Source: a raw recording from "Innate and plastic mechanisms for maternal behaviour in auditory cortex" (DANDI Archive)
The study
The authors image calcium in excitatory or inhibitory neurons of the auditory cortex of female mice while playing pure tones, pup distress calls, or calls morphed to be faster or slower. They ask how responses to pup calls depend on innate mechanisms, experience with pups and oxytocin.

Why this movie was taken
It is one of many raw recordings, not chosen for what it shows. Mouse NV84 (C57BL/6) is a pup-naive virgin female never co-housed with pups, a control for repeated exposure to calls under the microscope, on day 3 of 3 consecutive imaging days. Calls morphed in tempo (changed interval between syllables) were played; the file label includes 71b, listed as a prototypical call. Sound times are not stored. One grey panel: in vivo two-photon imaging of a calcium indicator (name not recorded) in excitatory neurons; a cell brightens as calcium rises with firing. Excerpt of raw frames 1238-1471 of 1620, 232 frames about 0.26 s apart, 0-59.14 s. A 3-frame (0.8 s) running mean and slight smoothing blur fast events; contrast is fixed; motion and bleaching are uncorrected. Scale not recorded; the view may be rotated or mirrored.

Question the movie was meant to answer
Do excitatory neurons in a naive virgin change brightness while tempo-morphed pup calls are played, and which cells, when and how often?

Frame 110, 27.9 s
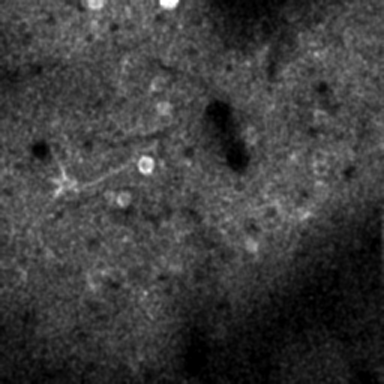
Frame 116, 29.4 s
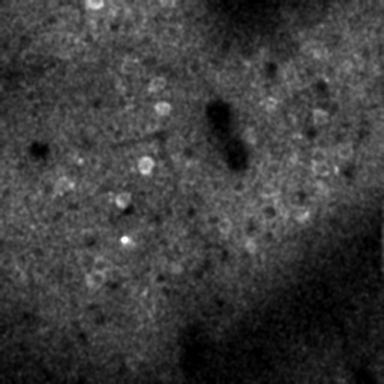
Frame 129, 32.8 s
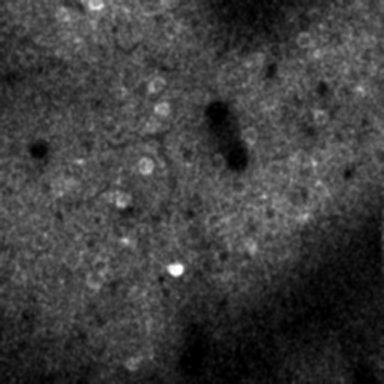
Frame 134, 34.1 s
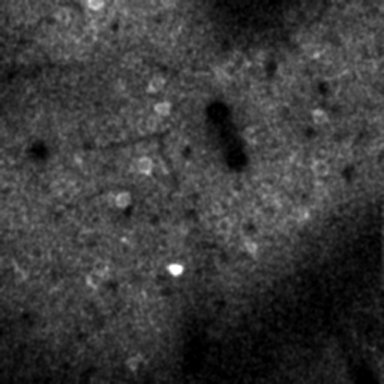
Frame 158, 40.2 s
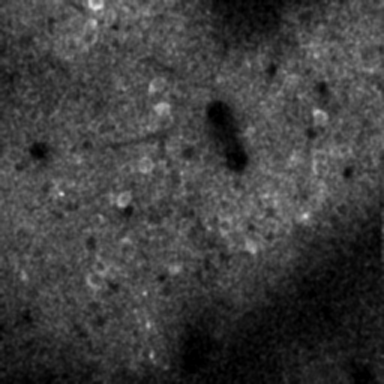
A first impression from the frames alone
A whole star of branches lights up twice in the same form, without a visible bright soma, then leaves a soma-sized glow. Seen: near 27.6-28.2 s and again near 44.5-45.3 s the same thin branches and the same long process appear, otherwise invisible in the sampled frames. The process fades first and a blurred soma-sized patch lingers (28.7, 45.6-45.8 s). Established: dendrites with a high surface-to-volume ratio usually clear calcium faster than somata. Inference: this is an all-or-none-like calcium event filling the dendrites of a neuron just off the plane, from spikes spreading back or from a dendritic spike. The selective, repeated recruitment of a whole arbor during two clustered network events is unusual here. A brief axial movement or a non-neuronal star-shaped cell with off-target expression are alternatives.

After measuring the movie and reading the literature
A hidden neuron's branches flash twice
A star of thin branches that is almost invisible at rest lit up in the same form twice, about 17 seconds apart, and dimmed within about a second each time, most likely because a nerve cell with its body just outside the imaged slice was active, though that body was never seen clearly.

The tests that would settle cause are missing: no z-stack to find the owning soma, no sound times, no cell marker. What follows is one arbor in one 59-second excerpt.

A star of thin branches with one long process, barely visible at rest, lights up twice beside a round vessel. Template matching over all 232 frames finds only these two strong moments and a weak bump between them. Branch shape agrees at r 0.88 against a noise ceiling of 0.90; the process agrees less well (0.60). With each event's mask tested on the other, branches rise about 51% and 64%, or 17 and 21 SD against at most 3.2 SD elsewhere.

Two details of the first reading hold only in part. The process fades ahead of the branches significantly in one event of two. The soma-sized glow is weaker than it looked: with its position taken from the other event, it clears its null only at frames 116-119, where the star itself re-rises; after event 2 it equals the largest null value. And only the second event coincides with a strong network moment.

Movement is a poor explanation for event 1, which has ordinary focus. Event 2 is less clean: focus dips at frames 173-175, and two quiet somata and a vessel deviate at 176. Yet the star peaks at 177, when focus has recovered, and the twenty worst-focus other frames show no star. Averaging of three frames blurs timing but cannot create branches.

In a second recording of the same field, a faint copy at about 13% strength appears once; injected stars at 30% would have been found in 92% or more of trials, so clear events are absent there. A look-alike in mouse NV60 falls on frames of deep focus loss, so I do not count it.

I infer a calcium transient filling the branches of an excitatory neuron whose body lies off the plane, about 0.85 likely. Spikes spreading back are the likeliest cause on prior knowledge, not on anything measured here. The ringed neuron at the end of the process is not the simple owner, since it was still dimming when the arbor first lit.

Nothing is new in kind. In motor cortex most dendritic transients coincide with global events (PMC6821494), and widespread tuft transients dominate in visual cortex layer 5 (PMC6974354). Auditory-cortex dendrites have been imaged too (PMC9233502). The source paper could not be opened; its record and abstract do not mention such events. Practical lesson, inferred: off-plane arbors can briefly enter regions of interest in such recordings.

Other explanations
1. Brief axial movement: about 0.07. For: the focus dip at 173-175; a -0.6 px shift at 109; two quiet somata on the right at z -2.7 and -2.9 and one vessel ratio at -2.3, all at frame 176. Against: event 1 has ordinary focus; the star peaks at 177, when focus has recovered; the 20 worst-focus frames outside the events average -0.2 units on the branches (max 8.7, against 40-60 in events); focus and branches correlate only 0.10-0.15 outside events; 28 other frames shifted by 0.5 px or more reach at most 4 units. It could still shape event 2's amplitude.
2. Astrocyte with off-target indicator: about 0.05. For: star shape by a vessel, weak soma evidence. Against: long thin process, one-second course (astrocyte whole-cell events usually last seconds, established knowledge), excitatory-neuron labelling. No marker test.
3. Dendritic spike without somatic firing: about 0.15, inside the neuronal reading. The weak glow means the soma evidence barely speaks against it.
4. Ringed neuron's own dendrites: about 0.03, against on timing.
5. Projection, averaging, excerpting: about 0.01 for making the star. Single plane, no projection; the 3-frame mean smears time but cannot draw branches; no repeated frames. It does blur onset and decay by about one frame, so the process-first order in event 1 is less precise. The excerpt is 232 of 1620 frames, so 'twice' and 'rare' hold only for 59 s.

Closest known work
NEAREST, opened at passages: PMC6821494 (Kerlin 2019): L2/3 and L5 pyramidal cells, mouse motor cortex; most dendritic transients coincide with global events, almost no independent activity in L2/3 dendrites; soma and dendrite decays differ. Same: whole-arbor recruitment. Differs: soma imaged, faster targeted imaging, a task.
PMC6974354 (Francioni 2019, opened at passages): L5 cells, awake mouse V1; sibling tuft branches r 0.92, slower soma kinetics, 1.4% of tuft events without a somatic event. Same: widespread transients. Differs: area, sparse labelling, soma imaged.
PMC9233502 (opened at passages): L2/3 tuft and basal dendrites, auditory cortex of anaesthetised mice, tone learning. Same area; not incidental arbors in soma-plane data.
PMC12121936 (abstract only): subcellular two-photon preprocessing.
LEFT AS NEW: nothing in kind; only this instance.

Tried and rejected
Movement: shifts, global and local focus with active pixels masked, vessels, quiet somata; rejected for event 1, not fully for event 2. Ringed-neuron ownership: rejected on timing. 'Two clustered network events': rejected for event 1. Withdrawn from my first version: NV60 as a clean repeat in another mouse (deep focus loss); the sister-movie signal as a branchless patch (the fit favours a faint star); vessel ratios 'within about 2 SD' (one vessel reaches 2.3). First patch mask was contaminated. Sound periodicity: neuropil autocorrelation only 0.2. Blind branched-event detector missed event 2, so its zeros are weak.

